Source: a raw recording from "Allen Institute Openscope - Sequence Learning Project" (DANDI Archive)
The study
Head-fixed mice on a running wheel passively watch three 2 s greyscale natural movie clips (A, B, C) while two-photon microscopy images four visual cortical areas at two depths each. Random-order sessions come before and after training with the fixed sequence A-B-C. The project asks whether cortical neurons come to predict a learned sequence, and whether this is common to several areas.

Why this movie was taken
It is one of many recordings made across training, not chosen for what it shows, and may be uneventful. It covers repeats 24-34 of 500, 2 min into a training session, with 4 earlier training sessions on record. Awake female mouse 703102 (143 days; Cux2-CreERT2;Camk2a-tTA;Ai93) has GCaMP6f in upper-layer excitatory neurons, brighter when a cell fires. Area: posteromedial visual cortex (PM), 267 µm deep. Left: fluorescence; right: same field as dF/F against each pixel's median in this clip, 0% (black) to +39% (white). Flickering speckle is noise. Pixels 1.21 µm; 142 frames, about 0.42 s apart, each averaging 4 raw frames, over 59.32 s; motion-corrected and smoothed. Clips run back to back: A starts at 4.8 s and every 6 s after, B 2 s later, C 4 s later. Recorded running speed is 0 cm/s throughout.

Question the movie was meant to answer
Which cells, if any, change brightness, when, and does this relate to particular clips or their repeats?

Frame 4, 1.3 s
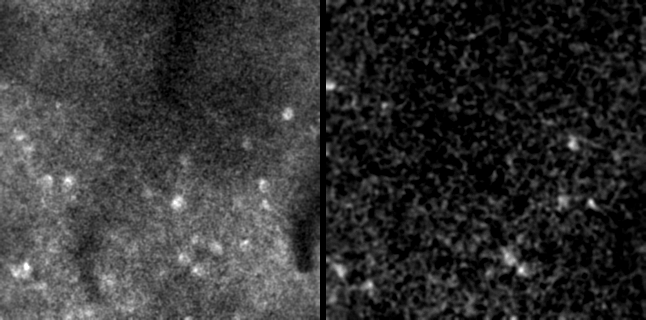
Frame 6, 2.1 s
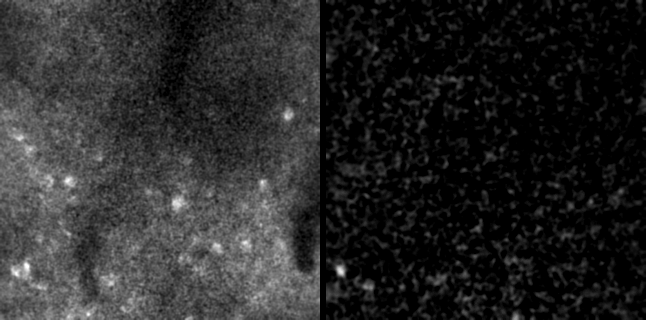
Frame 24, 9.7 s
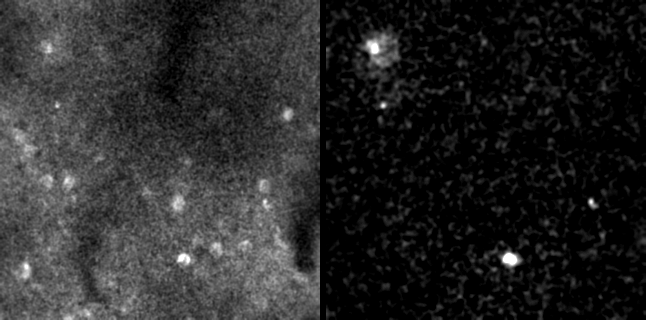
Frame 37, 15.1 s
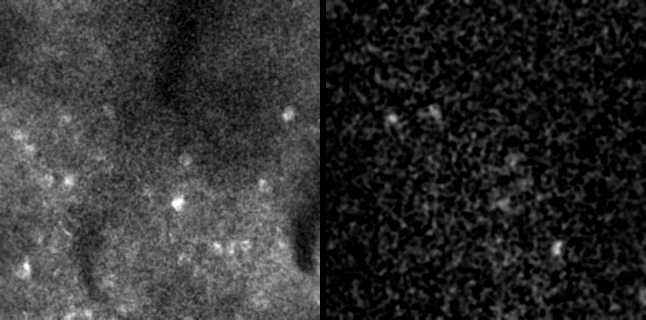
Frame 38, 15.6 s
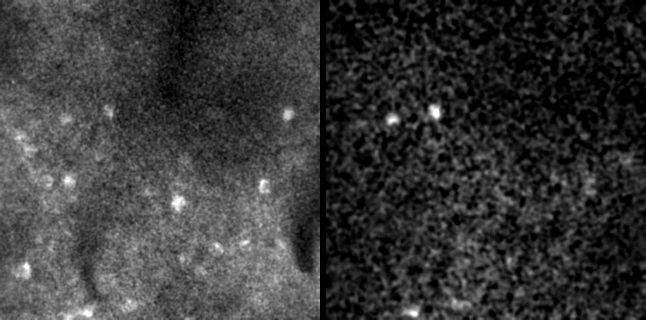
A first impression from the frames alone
One neuron marks the A-to-B change in all ten repeats and is otherwise silent. The movie shows a brief burst, often one frame long, within about 0.3 s of B onset in every cycle (e.g. 0.8, 18.5, 36.6, 48.8, 54.7 s). Its strength varies, but its timing does not. A cell about 16 µm away fires at another phase (5.0 s), so shared neuropil or motion does not explain it. Such reliability is unusual in a field where most cells skip cycles. The rise often precedes B, so late-A image drive or anticipation are both possible. According to the earlier notes, a matched cell in the random-order session favours late-A images, though that match and the different running state limit the argument. What remains unexplained is why this cell is so reliable and its neighbours are not.

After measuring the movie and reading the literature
One cell fires as clip A ends
A single visual-cortex neuron brightens briefly at the end of movie clip A in 10 of 10 repeats, and the matched cell did so at 5 of 5 A endings before training whatever followed, so the last images of A are a more likely cause than a learned prediction of clip B.

The first reader's observation is real. One small soma in the lower centre of this PM field brightens at the A-to-B boundary in 10 of 10 cycles, by 15 to 54% dF/F, usually for one or two frames. Nothing outside ±0.65 s of the boundary exceeds 1.4 noise sd, and 20,000 random rotations of the cycles never reproduced the alignment. The surround is flat, the field does not shift at the peaks, and the neighbour 16 µm away is negatively correlated. Frame averaging and smoothing blur the event but could not lock it to the clips. The excerpt covers 10 of 500 repeats.

What the cell signals is less certain. The decisive test, correlation with the frames of A, could not be run, and no post-training random session of this mouse was available. The fitted rise is 0.06 s before B if frame times are frame starts, about 0.27 s before if they are centres. Either is too early for B's images to have driven PM. That leaves the last images of A, or expectation.

The random-order session before any recorded training helps to separate these. Registration recovers the cell to within about a pixel. It responds at 5 of 5 A endings, with grey (one), B (two) or C (two) next: mean 0.274, against 0.021 at 25 other boundaries. The result survives changes of aperture and window, and no other of 70 spots has a lower p, though one comes close. Onset there overlaps that in the trained session. So 'marks the A-to-B change' should read 'marks the end of A', for this one cell.

Some measurements weaken this. In the first training session the phase is the same, but only 5 of 10 cycles reach 3 sd. In the random session the cell also fires within some B and C clips, and one of 25 non-A boundaries reaches the weakest A ending, four with a wider window. The mouse ran in both earlier movies and was still here.

The reliability is not a puzzle for the dataset. This is the only spot of 70 in its field active in every cycle, but at least five V1 and two LM spots in other mice are equally reliable. The nearest paper opened, PMC8397750, describes sparse V1 movie episodes fixed in time with gain that varies over weeks; movie tuning in AM-PM is nearly universal. What remains new is one PM cell tested with different following clips.

A possible loss of the within-C response under fixed order (0 of 9 in each training movie) rests on a single matching transition in the random clip, and is only a lead.

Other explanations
1. Learned anticipation of B (about 5%). For: onset precedes B, 10/10 cycles. Against: 5/5 A endings before grey, B or C, before any recorded training, with no earlier onset later. A small learned addition is not excluded: no post-training random session was available.

2. Response to B onset, or to the A-to-B change (about 4%). For: peak at the boundary; a timing error near 0.2 s would help. Against: B after grey, B or C gives 0.00 to 0.07 at the boundary over 5 cases; onset is too early.

3. A-offset response (about 3%). For: every A ending is followed by a change. Against: B and C endings into grey give -0.03 to 0.03 (6 cases), so it would have to be specific to A, with almost no latency.

4. Interval timing from A onset (about 2%). Not separable from late-A images in these movies; if present it preceded training.

5. Motion, neuropil or neighbour bleed-through (about 1%). Against: no shift at peaks, flat surround, negative correlation with the neighbour.

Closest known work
PMC8397750 (Xia 2021; opened, passages), the nearest. Same: neurons respond to repeated natural movie clips in sparse episodes, stable in time but unstable in gain across weeks, as in this cell. Differs: V1, GCaMP6s, no A-B-C training or change of clip order. What is left as new is one PM cell whose clip-end response keeps its time when the following clip changes.

PMC10619982 (Purandare and Mehta 2023; opened, passages). Same: 97.1% of AM-PM units are movie-tuned, fields can be very short, and tuning remains in immobile mice. Differs: spikes, no learned clip order.

PMC10849505 (opened, passages). Same topic: V1 sequence learning, with training shifting more cells to fire near stimulus onset or just before the next transition. Differs: V1 gratings of 250 ms; the present cell had its timing before training.

PMC13496207 (search abstract only). It argues that ramping in passive mice is not prediction because naive animals show it; similar logic, different signal.

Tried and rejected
- Motion, duplicated frames, saturation and neuropil as the source.
- Chance alignment: rotations never reached the observed value.
- Dependence of the random-session result on aperture or window: none found for apertures of 3-6 px; a wider window weakens it to p=1.6e-4.
- Growth with training: mean boundary peaks are 0.27 (random), 0.11 (first training) and 0.29 (fifth), so no steady rise; focus, contrast and running also differ.
- 'Such reliability is unusual': rejected across the dataset.
- 'Otherwise silent' as a property of the cell: true in this movie, but not in the random session.
- Earlier onset after training: fits overlap.

